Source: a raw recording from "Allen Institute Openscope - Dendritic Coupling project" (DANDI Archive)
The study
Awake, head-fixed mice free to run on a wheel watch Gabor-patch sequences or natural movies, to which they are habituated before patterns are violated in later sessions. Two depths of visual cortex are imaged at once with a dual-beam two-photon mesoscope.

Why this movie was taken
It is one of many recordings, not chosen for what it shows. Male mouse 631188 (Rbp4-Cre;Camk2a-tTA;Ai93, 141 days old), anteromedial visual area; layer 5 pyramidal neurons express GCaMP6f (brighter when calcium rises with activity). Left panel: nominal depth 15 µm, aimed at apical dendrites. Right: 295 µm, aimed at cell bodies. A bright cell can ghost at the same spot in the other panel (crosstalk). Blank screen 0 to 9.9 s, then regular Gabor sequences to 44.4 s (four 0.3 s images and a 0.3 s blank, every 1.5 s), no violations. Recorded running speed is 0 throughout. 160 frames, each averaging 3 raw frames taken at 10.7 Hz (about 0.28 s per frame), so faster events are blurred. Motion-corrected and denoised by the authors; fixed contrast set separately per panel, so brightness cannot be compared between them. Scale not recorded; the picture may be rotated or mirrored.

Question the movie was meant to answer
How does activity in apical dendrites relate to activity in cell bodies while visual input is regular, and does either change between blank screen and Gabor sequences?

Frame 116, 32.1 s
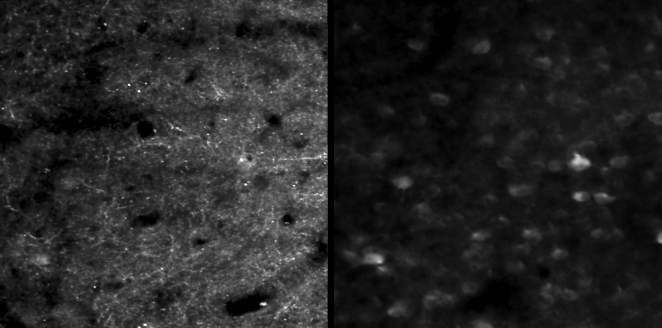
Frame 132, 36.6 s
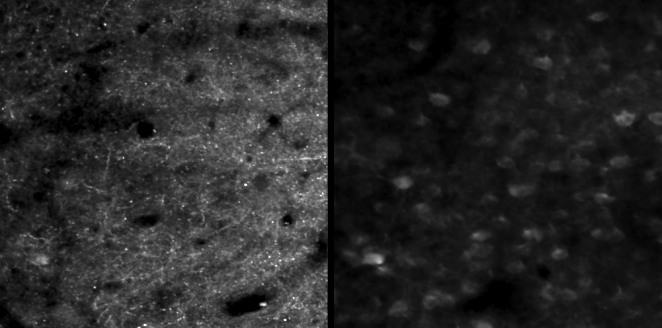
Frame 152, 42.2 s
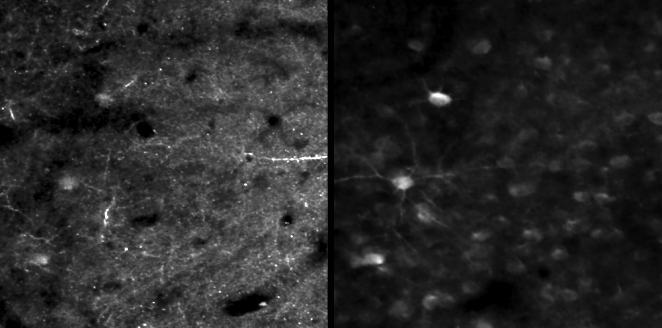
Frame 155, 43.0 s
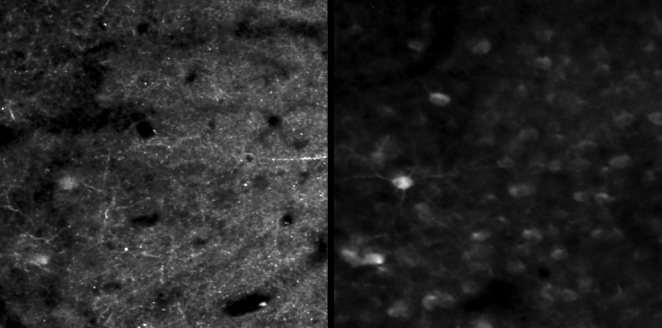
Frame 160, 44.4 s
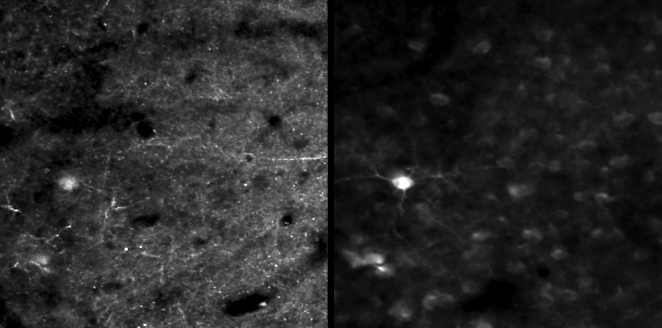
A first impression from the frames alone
Two star-cell bursts two seconds apart recruit different layer 1 stretches, with less of the tuft in the burst that has the brighter soma. Seen: at 42.2 to 42.4 s the lower vertical segment and whole edge branch flare while the soma is moderately bright. At 44.1 to 44.4 s the soma nears saturation, yet the lower stretch and edge branch hardly rise, and the upper end with a side branch lights instead. Inference: tuft recruitment may be branch-specific and not set by somatic calcium alone, through local input, inhibition or refractory dendritic conductances. Caveats: residual somatic calcium adds to the second burst, the movie ends during it, and the segment may be two overlapping processes.

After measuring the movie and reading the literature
One cell-body burst left most branches dim
In one of three calcium bursts of a single deep brain cell, the cell body brightened almost as much as before but its surface branch and most of its deep branches hardly did, while the nearby side branch that lit instead probably belongs to another cell.

What cannot be tested comes first: the clip ends during the key burst, spike rate is unknown, and no process is traced between planes. The result is one event in one cell.

A layer 5 cell with star-like basal dendrites bursts three times (frames 39-41, 152-153, 159-160). The first reader saw the last two recruit different layer 1 stretches. The picture is real: the lower vertical segment rises 192, 310 and 7; the side branch 20, 23 and 129, and removing local background does not change this. The "brighter soma" is not a larger event: the soma ROI is saturated at all three peaks, and the unsaturated ghost rises 121, 110 and 99. So in 1 of 3 bursts a somatic rise about 90 % of the previous one came with almost none in that segment. That tuft signals are not set by somatic calcium alone is therefore supported here.

Branch-specificity is not. Six of 8 basal branches also fell below half of their previous rise, though two (0.79, 0.68) nearly kept up with the soma rim (0.81). Of 12 layer 1 spots active with the star, 10 fell to 0.31 or less and two weak ones did not. The loss is thus broad but uneven. The segment and basal branches were level with or ahead of the ghost near the earlier peaks, so truncation is unlikely, though this burst rose more slowly.

The side branch is probably another neuron's. The same field is recognisable eleven days later in rec_15983972. There the star's one burst lights the matching vertical process (r 0.77-0.92), and at frames 147-148 an oblique process with a spur at the matching place lights with the star flat. Against this, the spur also rose in the star burst (55 against 155; background 23), perhaps by bleeding light, and the link to other layer 1 pieces rests on one event. No owner was found. The edge branch's right end flares without the star, so its ownership is also uncertain.

Averaging three raw frames and denoising could blur timing and mix neighbouring processes, and the shallow plane is densely labelled; neither easily turns a 310-unit rise into 7. The excerpt's end could hide a later rise. Residual calcium and indicator nonlinearity could inflate the soma.

The nearest opened paper, PMC6974354, reports about 40 % of layer 5 somatic events attenuating toward the tuft and under 3 % of tuft events being branch-specific, and warns of overlapping processes. Basal attenuation is known in slices (PMC5504123). What is left is the size of the unmatched somatic event, seen once. Other star bursts in the 42,277-frame recording would settle it.

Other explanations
A. Branch-specific recruitment inside one neuron (first reader). For: lower segment and side branch adjoin; the node responds in all three bursts; basal loss is uneven (0.14-0.79). Against: the loss reaches 6 of 8 basal branches, and the side-branch site lights without the star in the later movie. About 15 %.
B. Truncation: the dendrites would have risen after frame 160. Against, for the lower segment: in b1 and b2 it was level with or ahead of the ghost (frame 39: 47 % vs 39 %; frame 40: 100 vs 81; frame 152: 98 vs 58). For basal branches: at frame 40 all eight were at 0.92-1.00 of peak with the ghost at 0.81, and at frame 152 at 0.58-1.00 with the ghost at 0.58. But b3 rose more slowly, so a different lag cannot be excluded. About 8 % as sole cause.
C. Lower segment belongs to another cell active in both population events. For: c105_97 has r 0.80 and c90_213 0.65, as high as or higher than the star soma's 0.63. Against: c105_97 is silent in b1; c90_213 has events at 5, 21 and 139 with no segment response (traces); in the later movie their mapped positions give 0.08 and 0.09 against 0.77 for the star. About 8 %.
D. Refractory or inhibited dendrites two seconds after b2. One close pair of bursts only, so untestable; about 20 %, overlapping the main reading.
E. Artefact of drift, display, ghost or averaging: drift small, saturation bypassed with the ghost, lower segment away from the ghost. About 4 %.

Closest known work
Nearest: PMC6974354 (Francioni, Padamsey, Rochefort 2019), opened, passages read. Same: awake mouse layer 5 soma, trunk and tuft calcium; about 40 % of somatic events attenuate with amplitude and distance toward the tuft, read as low-frequency back-propagation; under 3 % of tuft transients are branch-specific; overlapping processes of other labelled cells are named as a trap. Differs: sparse labelling with reconstruction, GCaMP6s for two planes, V1 not AM; the passages read do not measure basal dendrites. Left as new: only that the poorly matched event had about 90 % of a recruited burst's somatic increment and also spared most basal branches, in 1 event.
PMC5504123, opened, passages read. Same: back-propagated calcium in L5 basal dendrites declines and depends on spike pattern. Differs: evoked spikes in recorded cells, no tuft.
PMC13537764, opened, passages read. Same: dense L5 tuft imaging precludes unambiguous tracing. Differs: frontal cortex, population coding.
PMC10192216, opened, passages read. Same programme. Differs: population dataset.
Hill et al. 2013 PNAS (basal and tuft activity during L5 firing): seen as a reference in a check, searched in a check, not found, not opened.

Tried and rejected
Drift (at most 0.25 px): rejected. Soma ROI for comparing burst size: rejected for saturation, ghost used. Truncation tested by lead and lag for the lower segment and eight basal branches. Local background removed; the lower-segment result holds, two basal branches move closer to the soma. Lower segment as c90_213's: rejected. Side branch as the deep blob's process: dropped, because the mapped blob was flat at frame 148 of the later movie and active around the star burst there. My earlier statement that every other star-coactive L1 spot fails was wrong: 10 of 12 do. Mapping L1 pixels from the later movie by one rigid shift registers at only r 0.56, so it is support only. Half-rise times for ROIs that did not respond in a burst were dropped. rec_15983852 is another field. Movies of other mice not opened; they cannot contain this cell.

